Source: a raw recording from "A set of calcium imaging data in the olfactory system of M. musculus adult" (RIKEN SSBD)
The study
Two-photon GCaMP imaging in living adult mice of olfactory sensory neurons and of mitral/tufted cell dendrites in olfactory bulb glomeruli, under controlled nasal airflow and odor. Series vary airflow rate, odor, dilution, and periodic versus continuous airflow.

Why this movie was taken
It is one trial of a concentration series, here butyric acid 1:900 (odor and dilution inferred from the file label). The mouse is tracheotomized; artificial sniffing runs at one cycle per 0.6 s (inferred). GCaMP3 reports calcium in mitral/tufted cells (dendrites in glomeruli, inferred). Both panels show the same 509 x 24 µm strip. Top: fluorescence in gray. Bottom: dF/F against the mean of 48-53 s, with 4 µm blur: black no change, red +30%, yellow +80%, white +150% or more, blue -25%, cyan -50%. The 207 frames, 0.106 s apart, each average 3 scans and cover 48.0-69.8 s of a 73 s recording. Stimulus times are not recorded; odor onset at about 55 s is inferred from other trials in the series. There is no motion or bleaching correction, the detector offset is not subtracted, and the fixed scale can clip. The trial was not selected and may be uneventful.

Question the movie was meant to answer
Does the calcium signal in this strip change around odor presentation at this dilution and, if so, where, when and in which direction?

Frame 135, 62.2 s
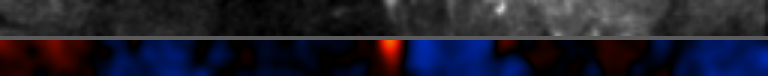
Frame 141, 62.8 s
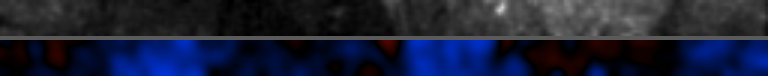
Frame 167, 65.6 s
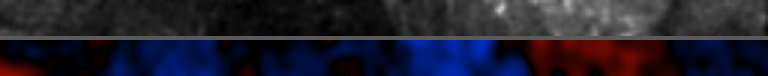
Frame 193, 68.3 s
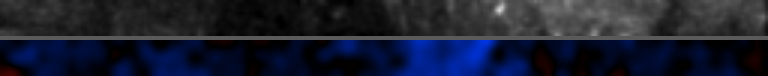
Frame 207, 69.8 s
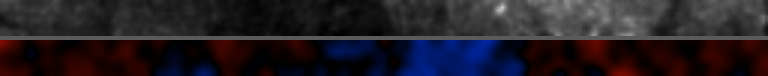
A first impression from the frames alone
Strong odor responders undershoot for seconds, lose their airflow pulse and recover at different rates. Seen: after the response ends at about 62.0 s both strong responders sink to roughly -13 to -15%. The moderately dim territory returns to baseline by the end, while the near bright neuropil is still about 9-13% low at 69.8 s. Their airflow pulse falls from about 5% to about 1-1.5% while the far part keeps pulsing. Inference: sensory neurons of the activated receptor types may stay adapted and so also respond less to airflow, or their terminals may stay presynaptically inhibited. Two glomeruli with similar peak responses but different recovery suggest a receptor-specific or glomerulus-specific memory of odor exposure.

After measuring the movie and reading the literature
After odor, driven patches stop following airflow
In one trial in one mouse, the two olfactory bulb patches most strongly driven by butyric acid fell below their starting signal after the response and almost stopped following the sniff rhythm; one regained its mean level within about 6 s but not its full rhythm, the other was still low 8 s later, and a third, weakly excited patch had already been silenced during the odor.

This is one trial in one mouse, with no sibling movie, no static marker and no recording beyond 7.8 s after the response. The cause is untested.

Air is drawn past the nose every 0.6 s, and most of the strip shows a calcium ripple at that rate. Butyric acid drove two territories about equally, dim D (+95%) and near bright N (+102%). After about 62 s D sank to -12% and N to -14%. Their ripples fell from 5.0 to 1.2-2.5 and from 4.5 to 0.4-1.5, while far and left patches kept theirs; the gray panel agrees. D's mean returned by about 67 s, without its full ripple. N ended near -11. Slopes were 2.1 and 0.5 %/s.

The first reader's rule, that strong responders undershoot, is incomplete. A right-hand patch, barely excited (+8), lost mean and ripple during the odor and recovered from about 65 s; a dark zone with a +46% response did not undershoot. Of eight territories, the four that lost ripple all undershot, though two adjoin. Depth follows ripple lost (rho -0.93) better than response integral (-0.62), but earlier ripple size alone fails across the strip (-0.33). I infer that in these four the dip is mainly lost airflow-driven activity. Against this, D and N dip more (2.3 and 3.0 times their ripple) than the 1.7-1.8 predicted, and D's mean recovered alone.

Measurements that weaken the case: the bright spot I had taken as a marker responds to odor, so I withdraw it. D and N drifted down before odor; continued linearly, this covers N's mean deficit, though the rule fails in D, far and right and cannot remove the ripple. In-plane movement is at most 0.5 um; focus is untested.

Could processing produce it? Averaging three scans gives 5.7 frames per sniff and attenuates the ripple equally everywhere and always. Blur mixes borders, for instance N2 with N. The 48-53 s reference shifts depths by 2-3 points, and the detector offset makes them too small. The excerpt cuts N's recovery, so its duration is unknown. None of these alone should abolish ripple in some patches and spare others.

Site of loss is open. Receptor neurons use one cAMP route for odor and mechanical force and long odor adapts them; bulbar inhibition is nearly as likely, and the right patch shows silencing needing little excitation. The nearest paper opened, PMC8059884, reads sub-baseline mitral/tufted calcium as lost drive. What I did not find in print is loss of the airflow ripple for seconds with unequal recovery in two neighbours; the probable source was unreadable. It remains a new case of a known kind.

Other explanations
1. Bulbar inhibition, presynaptic or interglomerular. For: right was silenced during odor after weak excitation and recovered about 3 s after it. Against as the one cause: D and N dip only after odor, and N outlasts right. Receptor antagonism could also silence right. 40% for D and N; untested.
2. Intrinsic after-hyperpolarisation or calcium-extrusion undershoot. For: D and N had the largest loads, and their dips exceed the lost-pulse prediction. Against: integral means 71 and 79 but different recovery; extrusion alone would leave a pulse; right had no load. 10%.
3. Slow drift or bleaching. For: linear continuation of the pre-odor trend reaches N's mean deficit. Against: the same rule fails in D, far and right; N slopes upward after 63 s; pulse loss unexplained. 10% as main cause of N's persistent mean, 3% for the whole pattern.
4. Motion or focus. Against: in-plane shift <=0.5 um, proportional dimming of N (slope 0.68, r 0.97), adjacent far patch rises, D and right reverse. Axial drift untested and no static marker. 5%.
5. Blood-volume absorption. Against: proportional darkening keeps the fractional pulse; N's fell about tenfold. 2%.
6. Airflow changed. Against: far and left kept their pulses. Excluded as a global cause; local airflow near particular receptors is not measured.
7. Processing: see full report; it can shift depths and blur borders but should not make the pulse vanish in some territories only.

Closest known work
NEAREST OPENED: PMC8059884. Dual glutamate/calcium imaging of mitral/tufted dendrites; suppressed calcium often accompanied glutamate below baseline, read as reduced drive (possibly sensory adaptation, receptor inhibition or loss of external tufted drive). Same: sub-baseline signal as lost drive. Differs: scored only to 0.5 s after odor. LEFT AS NEW, in passages I read: seconds-long loss of the plain-airflow pulse together with the baseline dip, and its unequal recovery in two neighbouring territories, in one trial.
PMC4585128 (opened): 30 s odor lowers later mitral/tufted glomerular odor responses for minutes, but not nerve-evoked ones; placed in sensory neurons. Differs: odor test pulses, not airflow pulse or baseline.
PMC8474650 (opened): output adapts more than input, heterogeneous output traces. Differs: repeated odor pulses.
PMC7198493 (opened): odor and mechanical responses share a cAMP route; neurons lacking OMP fall silent about 4.7 s after a puff, wild-type ones recover swiftly, which speaks against simple transfer to a wild-type mouse.
PMC13116878 (opened): glomerulus-specific basal activity partly driven by airflow, lowered by nostril plugging.
PMC6597857 (opened): artificial inhalation, clean-air responses and suppression. PMC11908152 (opened): glomeruli suppressed during odor, like right. PMC3578271 (opened): OFF and inhibited juxtaglomerular cells. PMC7073388 (opened) and PMC8127944 (opened): no undershoot in passages read. All were read as passages around search words, not in full.

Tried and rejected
Bright spot as static marker: withdrawn, it rose 0.48 to 0.82 in odor and its own pulse halved. Earlier pulse size as strip-wide predictor of depth: rejected (rho about -0.3); pulse lost and, within D and N, pulse size do predict it. Within far and right the sign of depth versus pulse size differed (+0.67, -0.98; 11 and 8 columns). Response size as sole predictor: rejected (right, dark). Linear drift as a general cause: fails in D, far, right; not excluded for N's mean. First fit at 1.68 Hz gave a false common phase drift; refitted at 1/0.6 Hz. Exact bookkeeping of mean against pulse: approximate only. Sibling movie refused. PMC11753175, PMC5990982, PMC4961582 not in the open collection.

